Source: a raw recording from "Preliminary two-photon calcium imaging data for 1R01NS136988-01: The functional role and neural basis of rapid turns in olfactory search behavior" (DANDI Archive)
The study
The authors image GLNO neurons, which relay self-motion information through the paired noduli to the EPG compass neurons of the fly's central complex, in tethered flying Drosophila during mechanical or visual stimulation simulating rotation at different speeds. They ask how mechanosensation contributes to estimating self-rotation during rapid flight turns (saccades).

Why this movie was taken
It is one of many recordings, here a visual yaw motion session in a 3-day-old female (UAS-GCaMP7f; UAS-tdTomato x R76E11-Gal4). It was not chosen for what it shows and may be uneventful. Left panel: GCaMP7f, brighter with calcium. Right panel: tdTomato, an activity-independent reference, same field. Channels were assigned from their dynamics because the file's labels appear swapped. The two noduli lie one above the other; which is the fly's left is not stated, and the picture may be rotated or mirrored. The 59.67 s excerpt has 157 frames, each averaging 6 raw frames (about 0.38 s), so faster changes are blurred. Background is subtracted, smoothing is light, and contrast is fixed separately for each panel. Motion and bleaching were not corrected for this movie. Stimulus times, wing movements and scale are not given.

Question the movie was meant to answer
Does GCaMP7f signal in the two noduli change over time during a visual yaw session, relative to tdTomato, and do the two sides change alike or differently?

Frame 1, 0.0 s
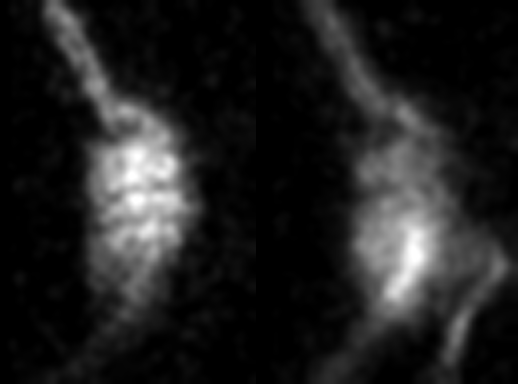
GLNO neurons carry information about the fly's own rotation into the paired noduli, small midline neuropils of the central complex. In other work, two such cells on each side run from the gall and lateral accessory lobe to the nodulus of their own side (PMC6283239), where they contact PEN neurons (PMC9477501). PEN neurons shift the activity bump of the EPG compass neurons as the fly turns, and in walking flies their calcium flip-flops between the two noduli with turn direction (PMC5440168). A GLNO calcium difference between the noduli could likewise encode turn direction, and this session asks whether visual yaw alone produces one.

At the start, GLNO processes already contain measurable calcium signal: GCaMP7f is strong in the upper nodulus and the adjoining part of the lower one, and fades toward the lower one's far end. The tract joining the upper nodulus is also clear in GCaMP7f, while the one joining the lower nodulus, probably the other side's input, is faint. tdTomato shows the opposite weighting, with the lower nodulus and a streak within it brightest, so the GCaMP7f pattern is not simply a copy of labelled membrane or expression. The upper side therefore probably has relatively higher calcium, although uneven reporter expression could contribute. One frame cannot separate a visual response from baseline activity.

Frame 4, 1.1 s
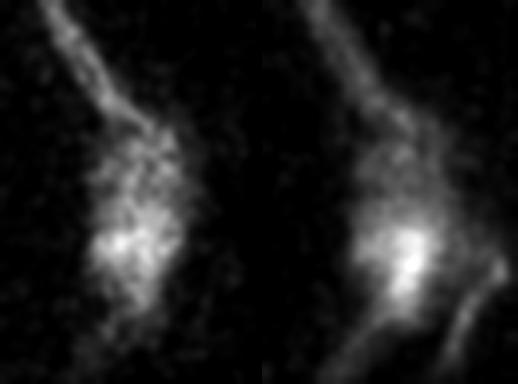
The calcium balance between the two noduli reverses within about a second, in two steps. The lower-side GLNO terminals gain GCaMP7f signal first, making the two sides nearly even at 0.4 s while the upper nodulus has barely changed. The upper side then falls, so that the lower leads from 0.8 s, and by 1.1 s it has lost about 40% of its starting signal. tdTomato stays strongest in the lower nodulus throughout. Its upper side dims by only about a fifth, in step with GCaMP7f there, while the side neurite hardly changes, so GCaMP7f light leaking into the reference channel explains this better than brain motion. Fixed uneven expression cannot explain the first pattern.

Opposite changes are what a turn-direction signal would produce, probably as one side's input rises and the other's drops. The upper side's fall over several hundred milliseconds also fits calcium clearance plus GCaMP7f's decay. Without stimulus or wing records, visual drive, a flight turn and spontaneous activity remain possible. The bright spots do not persist in place, so they cannot be taken as fixed clusters of terminals.

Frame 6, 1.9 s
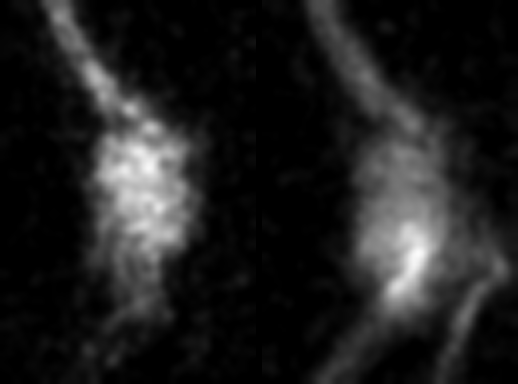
The GLNO terminals swing back toward the upper nodulus, so the lower side's lead lasted only about a second. GCaMP7f recovers in the upper nodulus by 1.5 s, when the two sides are nearly even. By 1.9 s the upper nodulus and the adjoining part of the lower one are strong, while the lower nodulus's far end has dimmed, much like the starting pattern. The lower side's loss over 0.4 to 0.8 s is compatible with reduced input followed by calcium clearance and GCaMP7f decay.

tdTomato remains strongest in the lower nodulus, which supports a real calcium change there. Its upper side brightens modestly along with GCaMP7f while the side neurite stays steady, which again looks more like leakage between channels than a shift in the imaged plane. Two opposite swings in under two seconds could reflect alternating visual motion or turning, but spontaneous fluctuation would also fit, and the stimulus times needed to decide are missing.

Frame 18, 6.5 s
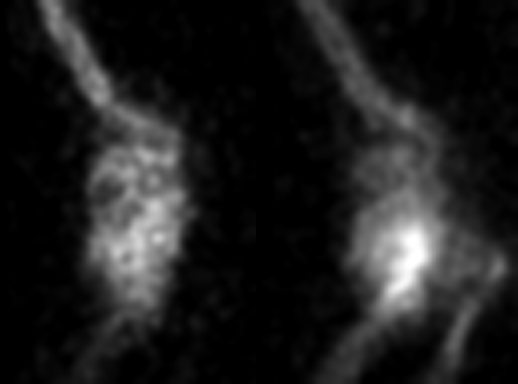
The GLNO terminals favour the upper nodulus until about 5.7 s, apart from a spell of joint activity, and then the balance swings back toward the lower one. At 2.7 to 3.1 s GCaMP7f is high on both sides, so the two inputs are not strictly reciprocal. The lower nodulus then loses calcium signal abruptly while the upper one stays strong from 3.4 to 5.0 s, when the asymmetry is greatest. tdTomato keeps its lower-side peak throughout that period, so the loss is unlikely to be tissue moving out of the plane. By 5.7 s the lower side has recovered much of its signal with the upper still high, by 6.1 s the two are nearly even, and by 6.5 s the upper side has dimmed and the lower leads. Lower-side recruitment thus precedes the upper-side loss.

tdTomato also dims somewhat in the upper nodulus and brightens in the lower at 6.5 s, following GCaMP7f in each place as leakage would. The upper-side lead lasts longer than the first lower-side lead, which weakens the idea of a fast, regular alternation. Sustained yaw drive, a prolonged turn attempt or slow spontaneous shifts could each produce it.

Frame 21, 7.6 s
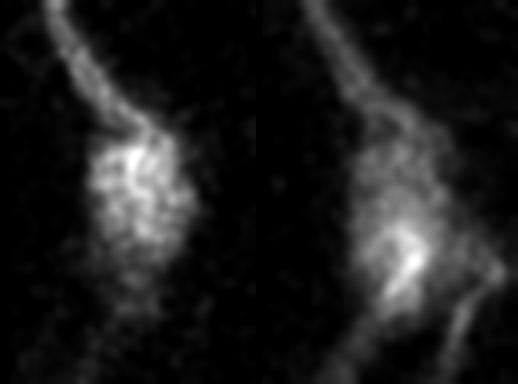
The GLNO terminals deepen their lower-side lead, then reverse it within about 0.8 s. At 6.9 s GCaMP7f is concentrated in the lower nodulus while the upper one dims. By 7.3 s the two are nearly even, and at 7.6 s the upper nodulus dominates as the lower one's far end loses most of its signal. The lower tract, faintly visible at 6.9 s, fades too, suggesting that calcium falls along the whole lower-side input and not just at its terminals. This second lower-side lead is brief like the first, so the system may be returning to an upper-side bias between short reversals, though two examples cannot establish that.

tdTomato stays strongest in the lower nodulus, so a calcium change is still the best reading. It again rises slightly in the upper nodulus and falls in the lower as GCaMP7f does. Leakage of GCaMP7f light into the reference channel would explain this recurring match more simply than motion, which should not mimic the calcium change on each side separately.

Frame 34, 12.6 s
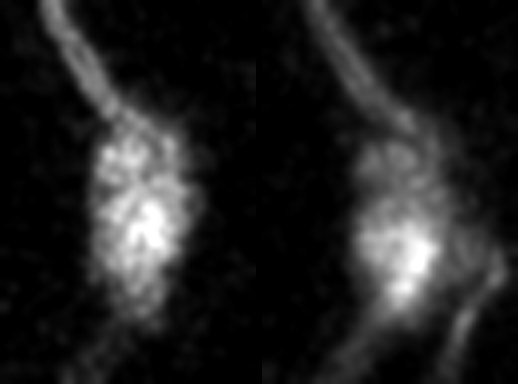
The lower-side GLNO terminals now account for most of the change, with calcium rising, falling and rising again while the upper side stays comparatively active. The upper nodulus leads through 9.2 s, with the lower one's far end nearly silent. By 9.9 s the lower nodulus has gained strong GCaMP7f signal without a matching upper-side loss, so both are high. It has dimmed again by 11.1 s, recovers by 11.9 s, and leads at 12.6 s while the upper side remains clearly active.

This joint activity, first seen at 2.7 s, suggests that the two inputs can be driven separately rather than as a strict push-pull pair. A lower-side burst over sustained upper-side activity would shift the left-right difference reaching PEN neurons. tdTomato also brightens a little in the lower nodulus at 12.6 s, probably through leakage, but the lower-side GCaMP7f gain is much larger. The uneven intervals do not reveal a clear stimulus rhythm.

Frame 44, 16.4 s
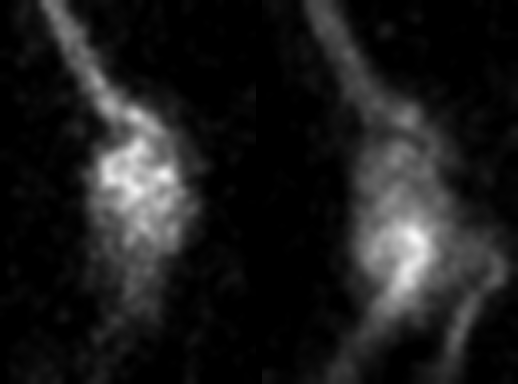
The GLNO terminals shift from joint activity with a lower-side lead to upper-side dominance, and the reversal is abrupt. Both noduli hold high GCaMP7f signal through 13.4 s. The upper one then drops while the lower stays high, and the lower side leads clearly from 13.8 to 14.5 s. By 14.9 s, one averaged frame later, the upper nodulus has recovered and the lower has lost nearly half its signal. The lower side then rebounds partly at 15.3 s and weakly again at 16.1 s under a steady upper-side lead, before its far end dims at 16.4 s.

So quick a rise above needs renewed calcium entry, and so quick a fall below suggests that lower-side drive stopped at about the same moment, perhaps through a shared turn-related signal or mutual inhibition. The partial rebounds suggest brief, weaker pulses of lower-side drive rather than one slow withdrawal. The two inputs thus appear able to act together or in opposition. tdTomato keeps its lower-side peak while GCaMP7f there falls, so motion is unlikely to explain the reversal. A return to upper-side bias fits earlier swings; visual drive remains unproven.

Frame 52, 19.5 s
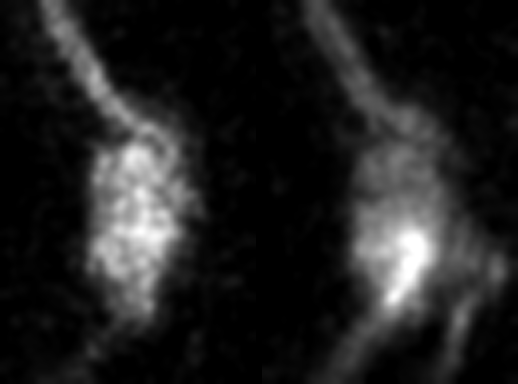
The GLNO terminals hold their upper-side bias for about 3 s, then abruptly recruit the lower side. Through 17.6 s GCaMP7f is concentrated in the upper nodulus and the adjoining part of the lower one, with the lower far end almost silent. At 18.0 s the lower nodulus gains modest calcium signal, which has largely subsided by 18.7 to 19.1 s, perhaps a weak or brief input. By 19.5 s it is strong right to its far end, doubling within one averaged frame. A sudden onset of drive would explain so quick a rise.

The upper nodulus dims only slightly, again favouring separately driven inputs over strict push-pull. tdTomato's lower streak also brightens at 19.5 s, but only by about a sixth, as leakage of GCaMP7f light would predict, and tdTomato was already strong there while GCaMP7f was nearly absent. Neither visual drive nor a turn attempt can be singled out.

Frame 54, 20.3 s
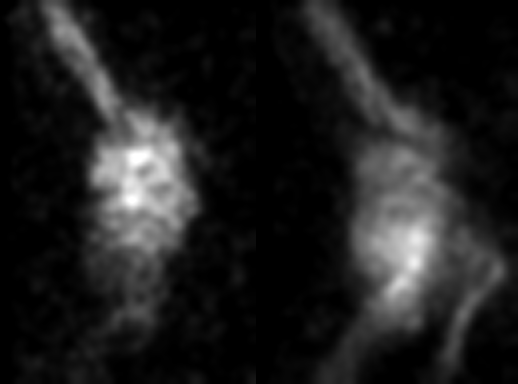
The lower-side GLNO terminals end their burst almost as quickly as it began, returning the pair to upper-side bias. GCaMP7f in the lower nodulus is already weaker by 19.9 s, and by 20.3 s its far end retains only a faint signal, while the upper nodulus strengthens and holds the brightest spots. A short pulse of drive that stops, leaving calcium clearance and GCaMP7f decay to set the fall, would fit this 0.8 s decline.

tdTomato's lower streak also dims and its upper side brightens slightly, each in step with GCaMP7f there, which again suggests leakage between the channels. Yet tdTomato stays strong in the lower nodulus where GCaMP7f nearly vanishes, which supports a real calcium drop. Such a transient would suit a brief turn signal, but a spontaneous burst fits equally well.

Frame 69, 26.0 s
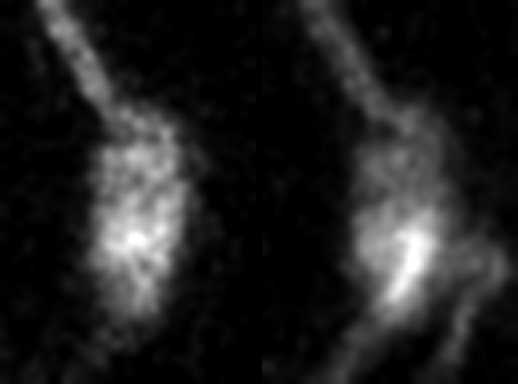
The lower-side GLNO terminals are recruited repeatedly against upper-side bias, several times partially and then strongly enough to take the lead. At 22.2 and 24.1 s, and more weakly at 23.3 s, the lower nodulus gains GCaMP7f signal while the upper one stays high. Each time it falls back, leaving the upper side dominant at 23.0 and 25.2 s. By 25.6 s the lower side has risen strongly with the upper still active, and at 26.0 s it leads as the upper one dims. Lower-side drive probably varies in strength, and opposition appears only in the last, larger swing, after the lower side has already risen. The rises come 1 to 2 s apart and differ in size, so they give no clear sign of a regular periodic drive.

tdTomato changes by less than a tenth during the partial rises, supporting real calcium entry. At 26.0 s its lower streak brightens and its upper side dims, following GCaMP7f in each place, while the side neurite, which has no clear GCaMP7f signal, keeps its brightness. Leakage therefore explains the match better than brain motion does.

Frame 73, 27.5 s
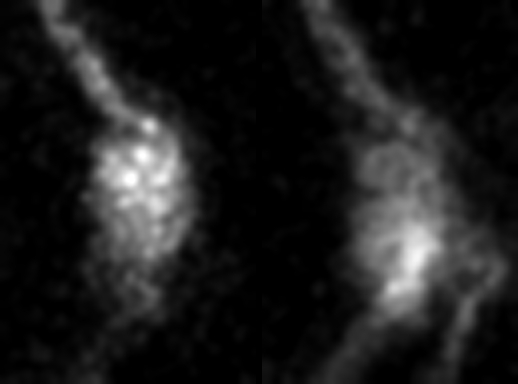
The GLNO terminals hand the lead back to the upper side over about 1.5 s, and the handover looks staged rather than a simple exchange. At 26.4 s GCaMP7f has fallen on both sides, by a similar fraction, so the lower-side burst wanes before the upper side recovers. The upper nodulus then regains most of its calcium signal in one averaged frame, at 26.8 s, while the lower side goes on declining. The main parts of both are similar at 27.2 s, and by 27.5 s the upper side dominates, with only weak signal at the lower far end. Lower-side drive probably ends or weakens first, with upper-side drive then resuming suddenly, consistent with separately controlled inputs.

tdTomato keeps its lower-side peak, so the reversal is mainly a calcium change. Whether this return to upper-side bias is visually driven remains open.

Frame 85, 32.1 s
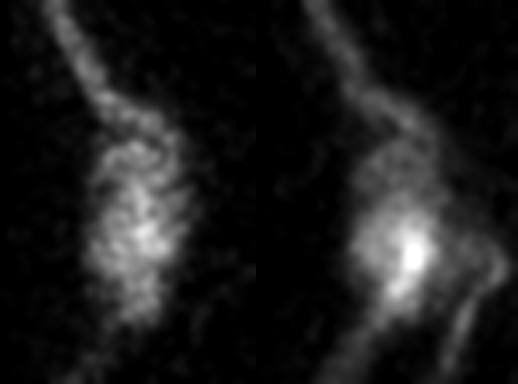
The GLNO terminals recruit the lower side twice more, each time breaking an upper-side bias. After near silence at the lower far end at 28.3 s, GCaMP7f rises there by 29.1 s while the upper nodulus dips only modestly. It subsides by 29.8 s and remains low at 30.6 s. By 31.0 s the lower nodulus has risen again with the upper still high, at 31.4 s it leads, and only by 32.1 s has the upper one clearly dimmed. Lower-side drive probably begins before upper-side drive wanes, again favouring separately controlled inputs.

GCaMP7f also reappears faintly in the lower tract during these rises, and the upper tract dims at 32.1 s, so each change seems to involve neurites as well as terminals. tdTomato's lower streak is strong even when GCaMP7f there nearly vanishes; its upper side dims with GCaMP7f through 32.1 s, as leakage would produce. The gaps since 26.0 s are roughly 3 and 2 s, so the bursts still show no regular period.

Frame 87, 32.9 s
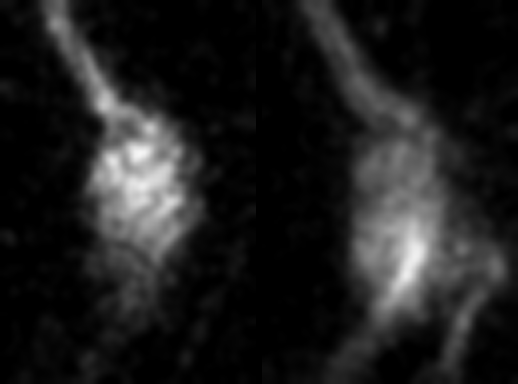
The GLNO terminals return to upper-side bias in a nearly synchronous exchange, unlike the staged handover before 27.5 s. By 32.5 s GCaMP7f has risen strongly in the upper nodulus and its tract, while the lower nodulus's far end has dimmed. At 32.9 s the pattern has largely settled, with only weak signal at that end. The upper side's rise needs renewed calcium entry, so its drive probably resumed about when lower-side drive stopped. Separately controlled inputs can therefore still switch together, as at 14.9 s, perhaps through a shared turn-related signal or mutual inhibition.

tdTomato's streak dims and its upper side brightens modestly, in step with GCaMP7f, probably through leakage, but its lower-side peak persists where GCaMP7f is weak. The active zone again extends past the upper nodulus and ends at a fairly sharp curved edge. Part of what I called the adjoining lower nodulus may thus hold upper-side terminals, although overlap in depth could look the same.

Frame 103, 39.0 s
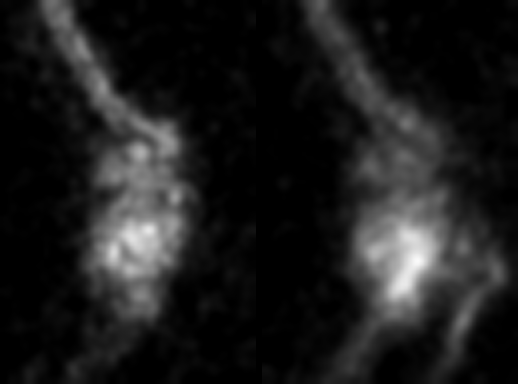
The GLNO terminals move from upper-side bias to joint activity, back to upper-side bias, and then to a lower-side lead. By 34.0 s the lower nodulus gains GCaMP7f signal, including a bright patch, and both sides stay active to about 35.6 s. The lower side is fading at 36.0 s, and its far end is nearly silent by 37.1 and 37.9 s. It begins to rise again at 38.3 s, before the upper side falls, and by 39.0 s it leads, with the upper one sharply dimmed and the lower tract faintly visible. The same pair thus shows shared drive and then opposition within 5 s, probably because each input's drive varies and is only sometimes coupled.

tdTomato's lower side also brightens at 39.0 s and its upper side dims, each following GCaMP7f there, so leakage is the likelier reason than motion. The lower active zone now includes tissue that was active with the upper side at 32.9 s, so the border between the two is blurred. Each GLNO cell is known to end in the nodulus of its own side (PMC6283239), so stacking in depth or optical blur is a likelier cause than intermixed terminals.

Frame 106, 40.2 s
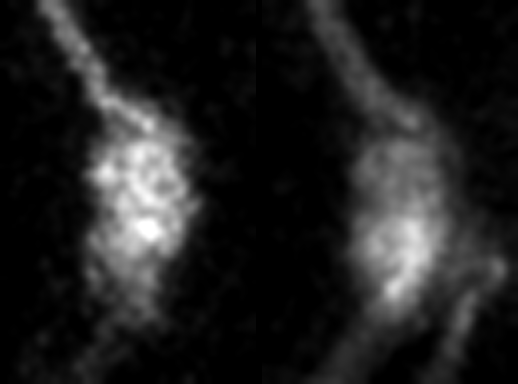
The upper-side GLNO terminals switch back on abruptly, ending a lower-side lead of at least 0.8 s. From 39.0 to 39.8 s the upper nodulus stays dim in GCaMP7f, dimmest at 39.4 and 39.8 s, while the lower one leads but loses its brightest patch. By 40.2 s the upper nodulus and its tract are strong, so nearly all the rise, more than a doubling, fits within one averaged frame, as the lower side's did at 19.5 s. Either input can therefore start suddenly, probably through a burst of spiking and calcium entry. The lower nodulus still holds moderate signal, so its drive has probably stopped or weakened, with calcium still clearing.

The brightest patch at 40.2 s lies between the noduli, close to where lower-side activity peaked at 39.4 s. New upper-side signal adding to the remaining lower-side signal, through blur or stacking in depth, would explain this. tdTomato's upper side brightens and its lower peak dims, following GCaMP7f as leakage would, and that peak stays in the lower nodulus.

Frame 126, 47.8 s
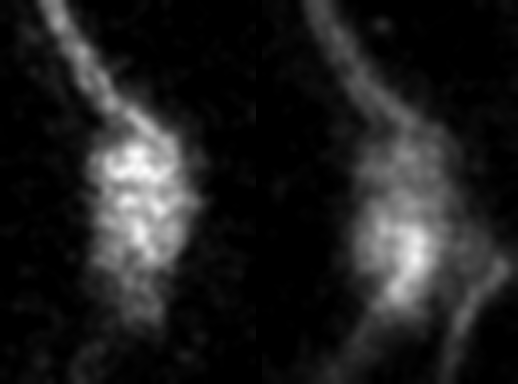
The GLNO terminals keep an upper-side bias that the lower side interrupts with separate bursts. At 40.5 s lower-side GCaMP7f has dropped and the upper nodulus dominates, so the previous lower-side drive had ended. A new lower-side burst rises within one averaged frame at 40.9 s, leads at 41.3 s as the upper side dips, and is gone by 42.8 s, leaving its far end nearly silent. After about 1.5 s of strong upper-side bias, the lower side climbs from 44.0 to 44.8 s, when the upper side dips sharply and the lower briefly leads. The upper recovers at 45.1 s, the lower wanes by 45.9 s, and both are active together at 46.7 s before the lower eases by 47.8 s.

Each of these bursts lasts about a second, suggesting pulses of drive rather than one slowly strengthening input. Opposition at 41.3 and 44.8 s, followed by joint activity at 46.7 s, again suggests inputs that are only sometimes coupled. tdTomato's lower peak rises modestly with lower GCaMP7f, probably through leakage. Visual drive remains unproven.

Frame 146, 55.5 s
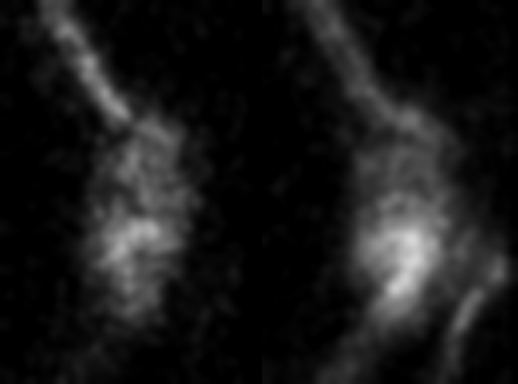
The GLNO terminals mostly hold an upper-side bias, but the upper input itself now weakens twice, each time reversing the balance. At 49.0 s the upper nodulus is strong and the lower one's far end nearly silent. By 50.5 s the upper side has lost about a quarter of its GCaMP7f signal while the lower stays weak. Only then does the lower side climb, so that it leads slightly at 50.9 to 51.3 s. The upper side recovers at 51.6 s as the lower falls, so bleaching is not the cause. Upper-side drive probably lapsed before the lower side was recruited, the opposite order from most earlier swings and further support for separately controlled inputs.

The lower side then bursts at 53.6 s, tripling within one averaged frame with almost no upper-side loss, and leads briefly at 54.0 s. From 55.1 s upper-side calcium collapses, and at 55.5 s the lower leads although its own signal is falling. Losing one input can therefore reverse the left-right difference reaching PEN neurons as well as a burst can. tdTomato's upper side dims less, in step with GCaMP7f, while the side neurite is steady, so leakage explains this better than motion.

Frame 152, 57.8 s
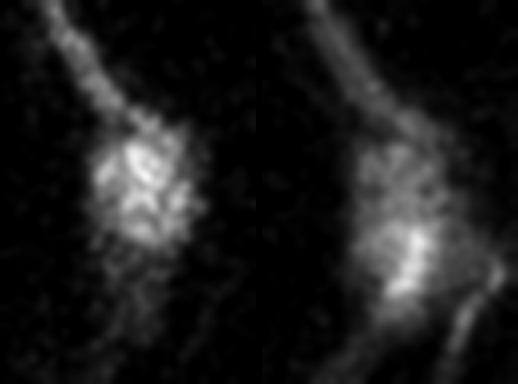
The GLNO terminals pass through a lull on both sides, build another lower-side burst, then snap back to upper-side bias. At 55.8 s the lower nodulus loses GCaMP7f signal while the upper one stays weak, leaving both low although tdTomato hardly changes, so both drives probably lapsed together. The lower side then climbs to a clear lead at 57.0 s while the upper stays dim. Upper-side calcium begins to recover at 57.4 s, when the lower still leads modestly, and surges by 57.8 s as the lower far end almost empties. The upper lapse has lasted over 2 s, the longest so far.

That final exchange combines fresh upper-side calcium entry with lower-side withdrawal, which fits a shared turn signal or mutual inhibition acting on otherwise separable inputs. tdTomato's upper side brightens at 57.8 s along with GCaMP7f, probably through leakage, and its lower peak persists. The two noduli therefore change both alike and oppositely during this session; whether visual yaw drives them remains unresolved.

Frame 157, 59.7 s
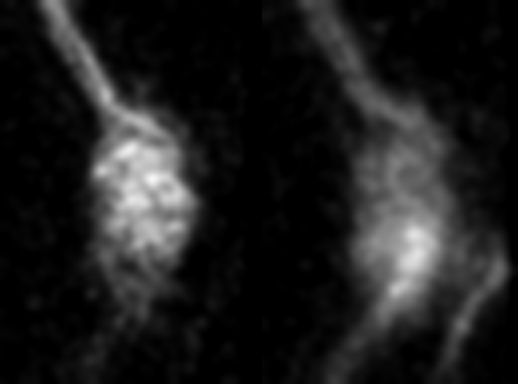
The GLNO terminals settle into upper-side bias and hold it for about 2 s, with only partial recruitment below. GCaMP7f stays strong throughout the upper nodulus and its tract, so upper-side drive is probably sustained after the surge at 57.8 s. The lower nodulus regains moderate signal at 58.1 s, reaching its far end, then declines through 58.9 s and is weak by 59.3 s. The upper side does not dim during this rise, so it was probably a weak pulse of lower-side drive. tdTomato keeps its lower peak.

The session thus ends much as it began, with GCaMP7f still bright, so bleaching has not driven the swings. Recurrent returns to upper-side bias suggest uneven baseline drive, punctuated by lower-side bursts and upper-side lapses. Linking these to visual yaw would require stimulus and wing records.

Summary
GLNO neurons carry self-rotation signals into the paired noduli. In other work, each GLNO cell ends in the nodulus of its own side (PMC6283239) and contacts PEN neurons there (PMC9477501), which shift the EPG heading bump, so a left-right calcium difference could signal turning. Here the GLNO terminals kept returning to an upper-side bias, present in about four fifths of frames, with lower-side recruitment breaking in at uneven intervals and no clear rhythm. The lower side led at 0.8 to 1.1, 6.1 to 6.9, 11.9 to 12.6, 13.8 to 14.5, 26.0 to 26.4, 31.4 to 32.1 and 39.0 to 39.8 s, briefly at 19.5, 41.3, 44.8, 50.9 to 51.3 and 54.0 s, and from 55.1 to 57.4 s. Some exchanges were opposed within one averaged frame (14.9, 32.5 and 57.8 s), while at other times both sides were active together (9.9, 13.4 and 46.7 s). The upper side began to lapse before the lower rose (50.5 s), and both sides were low at 55.8 s. The sharpest lower-side rises came with little upper-side loss (19.5 and 53.6 s). Probably each input has its own drive, only sometimes coupled to the other. Bright, recovering GCaMP7f rules out bleaching as the main cause.

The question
Yes for the signal changes. GCaMP7f clearly changes relative to tdTomato: the lower far end nearly empties at 17.1, 37.9 and 49.0 s while tdTomato still peaks in the lower nodulus. The two sides change both differently (1.1, 7.6, 14.9, 32.5 and 57.8 s) and alike (joint activity at 13.4 and 46.7 s; lull at 55.8 s); overall their signals are moderately opposed (correlation about -0.4). tdTomato shifts in the same direction as GCaMP7f in each nodulus, but much less in proportion. Because this match holds side by side without delay, while a tdTomato-bright side neurite stays steady, leakage of GCaMP7f light into the reference channel is a likelier cause than motion; the same match appears in other flies of the dataset. The reference is therefore not fully activity-independent, and a plain ratio would understate the swings. Visual yaw cannot be credited without stimulus and wing records, and side identity is unknown, so turn direction cannot be assigned.

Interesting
1. The two inputs seem separable but sometimes switch together (53.6 and 55.8 s versus 14.9, 32.5 and 57.8 s). Lower-side rises tend to precede upper-side loss, whereas sharp upper-side recoveries coincide with lower-side falls. They could carry a difference signal plus a shared flight or arousal signal. Moderately sure. Test: leakage-corrected traces, split into sum and difference and compared with wing-stroke amplitude and stimulus, with darkness and non-flight controls.

2. Tissue between the noduli brightens during either side's activity, and a bright patch there at 40.2 s accompanies an upper-side surge over remaining lower-side signal. Since GLNO cells are known to end on their own side, stacking in depth or blur is likelier than intermixed left and right terminals. Low confidence. Test: volumetric imaging or single-side labelling.

3. A side neurite beside the lower nodulus shows tdTomato as bright as the upper tract's but no clear GCaMP7f signal at any time. It could be a quiet GLNO branch, or another R76E11 cell type with low calcium or weak GCaMP7f expression. Sure of the mismatch, unsure of its cause. Test: multicolour single-cell labelling, anti-GFP staining and stimulation during imaging.

